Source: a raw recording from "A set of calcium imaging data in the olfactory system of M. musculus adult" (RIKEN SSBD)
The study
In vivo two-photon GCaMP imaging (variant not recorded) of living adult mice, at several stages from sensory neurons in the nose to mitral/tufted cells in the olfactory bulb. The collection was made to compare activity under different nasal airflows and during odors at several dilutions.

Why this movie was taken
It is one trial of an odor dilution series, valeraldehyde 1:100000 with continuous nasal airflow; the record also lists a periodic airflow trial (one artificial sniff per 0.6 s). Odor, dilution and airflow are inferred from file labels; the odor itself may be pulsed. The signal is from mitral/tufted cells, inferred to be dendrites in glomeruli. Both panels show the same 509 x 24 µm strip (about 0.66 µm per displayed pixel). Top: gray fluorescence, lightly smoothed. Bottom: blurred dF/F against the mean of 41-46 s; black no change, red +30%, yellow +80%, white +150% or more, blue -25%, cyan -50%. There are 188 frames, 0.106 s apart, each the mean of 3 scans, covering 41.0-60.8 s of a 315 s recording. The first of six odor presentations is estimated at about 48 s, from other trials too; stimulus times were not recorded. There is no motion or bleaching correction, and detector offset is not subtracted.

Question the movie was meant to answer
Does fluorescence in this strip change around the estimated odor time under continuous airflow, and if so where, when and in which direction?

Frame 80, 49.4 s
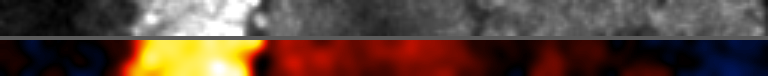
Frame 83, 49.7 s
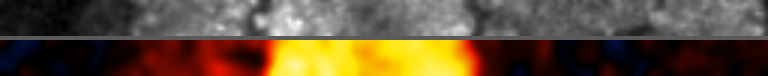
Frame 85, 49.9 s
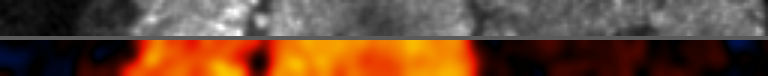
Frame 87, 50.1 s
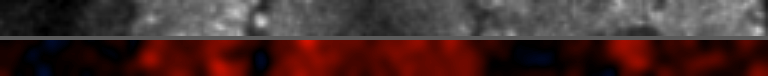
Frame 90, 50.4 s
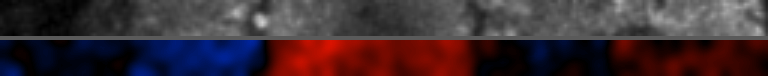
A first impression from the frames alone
Dominance passes back and forth between the two neighbouring units. After a shared onset, the stronger calcium signal keeps changing sides. The narrower unit leads at 49.2-49.5 s, the wider at 49.6-49.9 s and again at 50.3-50.6 s, the narrower at 51.1-51.4 s, the wider weakly at 51.6-51.9 s and the narrower at 52.0 s. This resembles partial alternation more than a shared response fading at two rates. Inference: mutual inhibition through periglomerular or short-axon cells with slow adaptation could produce such switching. Separate receptor inputs with different kinetics could mimic it. The near-equal decline at 50.0-50.1 s argues against strict alternation, and this is one trial.

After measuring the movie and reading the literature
Two neighbouring glomeruli answer one odor in turns
In both of two recordings of the same spot, two neighbouring smell-processing units respond together to an odor and then swap which is stronger, narrow then wide then narrow, over about two seconds; why they do so, and whether they inhibit each other, was not tested.

What cannot be run comes first: odor presentations 2-6, stimulus and breathing traces, receptor-axon input and local silencing are all unavailable. The cause of the pattern is therefore untested. The claim covers one pair of compartments in two trials, one presentation each.

What is seen: the two compartments, probably glomeruli viewed through mitral/tufted dendrites, start within one frame of each other. Of six reported lead periods, four exceed noise. The narrow unit leads at 49.15-49.5 s, the wide one at 49.7-49.8 and again at 50.3-50.7 s, while the narrow unit is below baseline, and the narrow one at 51.1-51.4 s. That is one narrow-wide-narrow sequence. The tie between the two wide leads depends on scaling. The last two reported leads are noise.

The periodic-airflow movie shows the same order about 0.1 s later. All four leads pass there, in raw and in sniff-corrected data; the last one fails if each unit is scaled to its own peak. The difference trace matches across trials at 0.88, against at most 0.51 elsewhere in the movie. Each unit matches itself, not its neighbour, once the signal shared with the adjacent region is removed. Without that step the adjacent region also matches well, up to 0.72. The tie and the narrow unit's second bump, 46% against about 10%, do not repeat.

Could processing make this? Each frame averages three scans and the colour panel is blurred over 4 µm. This smooths over about 0.1 s, so one-frame lags are uncertain, but it cannot create opposite changes in two units lasting 0.2-0.4 s. Detector offset and the 150% ceiling affect sizes; the sign of the four leads survived the tested weights in the continuous trial. The excerpt hides five presentations and may give an unrepresentative first response.

Repetition fits two fixed time courses, and equally a fixed inhibitory circuit. Early changes share direction, with the narrow unit about 0.1 s behind, which favours shared drive with different kinetics. Opposition at 50.3-50.7 s and one difference between trials hint at competition and no more. The wide unit's two bursts, about 0.6 s apart without an airflow rhythm, could reflect a double odor pulse.

The nearest opened paper, PMC8059884, already reports changing relative activity across glomeruli and attributes most of it to excitatory input. The likely source paper was not readable. What remains new is one repeatable example.

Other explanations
1. Mutual inhibition with adaptation (first reader). About 15% as main cause; untested. For: A is below baseline while B stays up at 50.3-50.7 s in both trials; where the trials differ, B is larger and A smaller in the periodic one (residual r = -0.57; -0.88 over frames 82-88); con derivative r from frame 88 is -0.32. Against: both fall together at 49.2-49.5 s and rise together at 49.7-49.9 s; late level r is only -0.05 in con and -0.23 in per. The residual is one difference between two trials, confounded by airflow and lag.
2. Two odor pulses or mixing in the tubing. About 30% for B's second burst, compatible with the best explanation. For: B bursts twice about 0.6 s apart without an airflow rhythm. Against as sole cause: A's second bump nearly vanishes in the periodic trial. Stimulus not recorded.
3. Sniff-phase difference. Below 10% in this movie. The periodic trial does alternate before odor (A-B r = -0.51; peaks about 0.2 s apart in a 0.599 s cycle), but the continuous trial has no such rhythm (r = 0.00) and gives the same order. Residual breathing flow during odor cannot be excluded.
4. Motion, focus, bleaching, averaging or display scaling. Below 3% for the four leads; noise does explain the last two claimed leads and scaling decides the tie.

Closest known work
Nearest: PMC8059884 (opened in passages): glutamate and calcium in mitral/tufted tufts. Same: relative glutamate levels across glomeruli change during an odor; biphasic responses occur (3.5% of glutamate pairs); postsynaptic calcium follows input, with little evidence for lateral inhibition. Differs: population vectors over many odors, no pairwise lead order, no continuous against periodic airflow comparison. Left as new: only this example, one adjacent pair whose A-B-A order recurs under two airflows.
PMC6597857 (opened in passages): cell-type-specific inhalation-linked dynamics and rare suppression; not neighbouring pairs.
PMC3432043 (opened in passages): slow rhythm mainly airflow-driven, and cites absence of slow patterning during continuous odor; makes B's second burst mildly unexpected. Rat, intracellular.
PMC8127944 (opened in passages): glomeruli follow fluctuating odor concentration; supports the pulse rival.
PMC3610170 (opened in passages): state-dependent mitral/tufted time courses; no switching in passages read.
PMC3240484 (abstract opening only): glomerulus-specific receptor neuron burst timing.
PMC6565375 (abstract opening only): reciprocal inhibition between interneurons; possible substrate only.

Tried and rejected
- Alternation past 51.5 s: within noise in both trials.
- A real tie at 49.9-50.1 s: depends on scaling, absent in the periodic trial.
- Hidden 0.6 s rhythm in the continuous trial: power fraction at 1.66 Hz 0.01-0.06 before odor, against 0.89-0.92 for A and B in the periodic movie, where the same test finds it.
- Sniff modulation as source of the repeat: removing the fitted rhythm leaves r = 0.88.
- Single-frame 3 SD lead count in raw periodic data finds only two leads, because sniff noise is large; the window test on raw data does recover all four (z 13.7, -8.4, -4.2, 3.5). After sniff removal a one-frame B lead also appears at onset.
- Onset lead at 49.05 s (frame 77): sign depends on scaling, not claimed.
- Neighbour-unit comparison alone as proof of specificity: C matched well too, so C was regressed out.
- Motion and duplicates: none that matters; first motion script failed and was rerun. A 17.8 px jump at periodic frame 86 is probably a registration failure, since the other window moved 0.0 px.
- Residual anticorrelation as proof of inhibition: two trials, confounded.

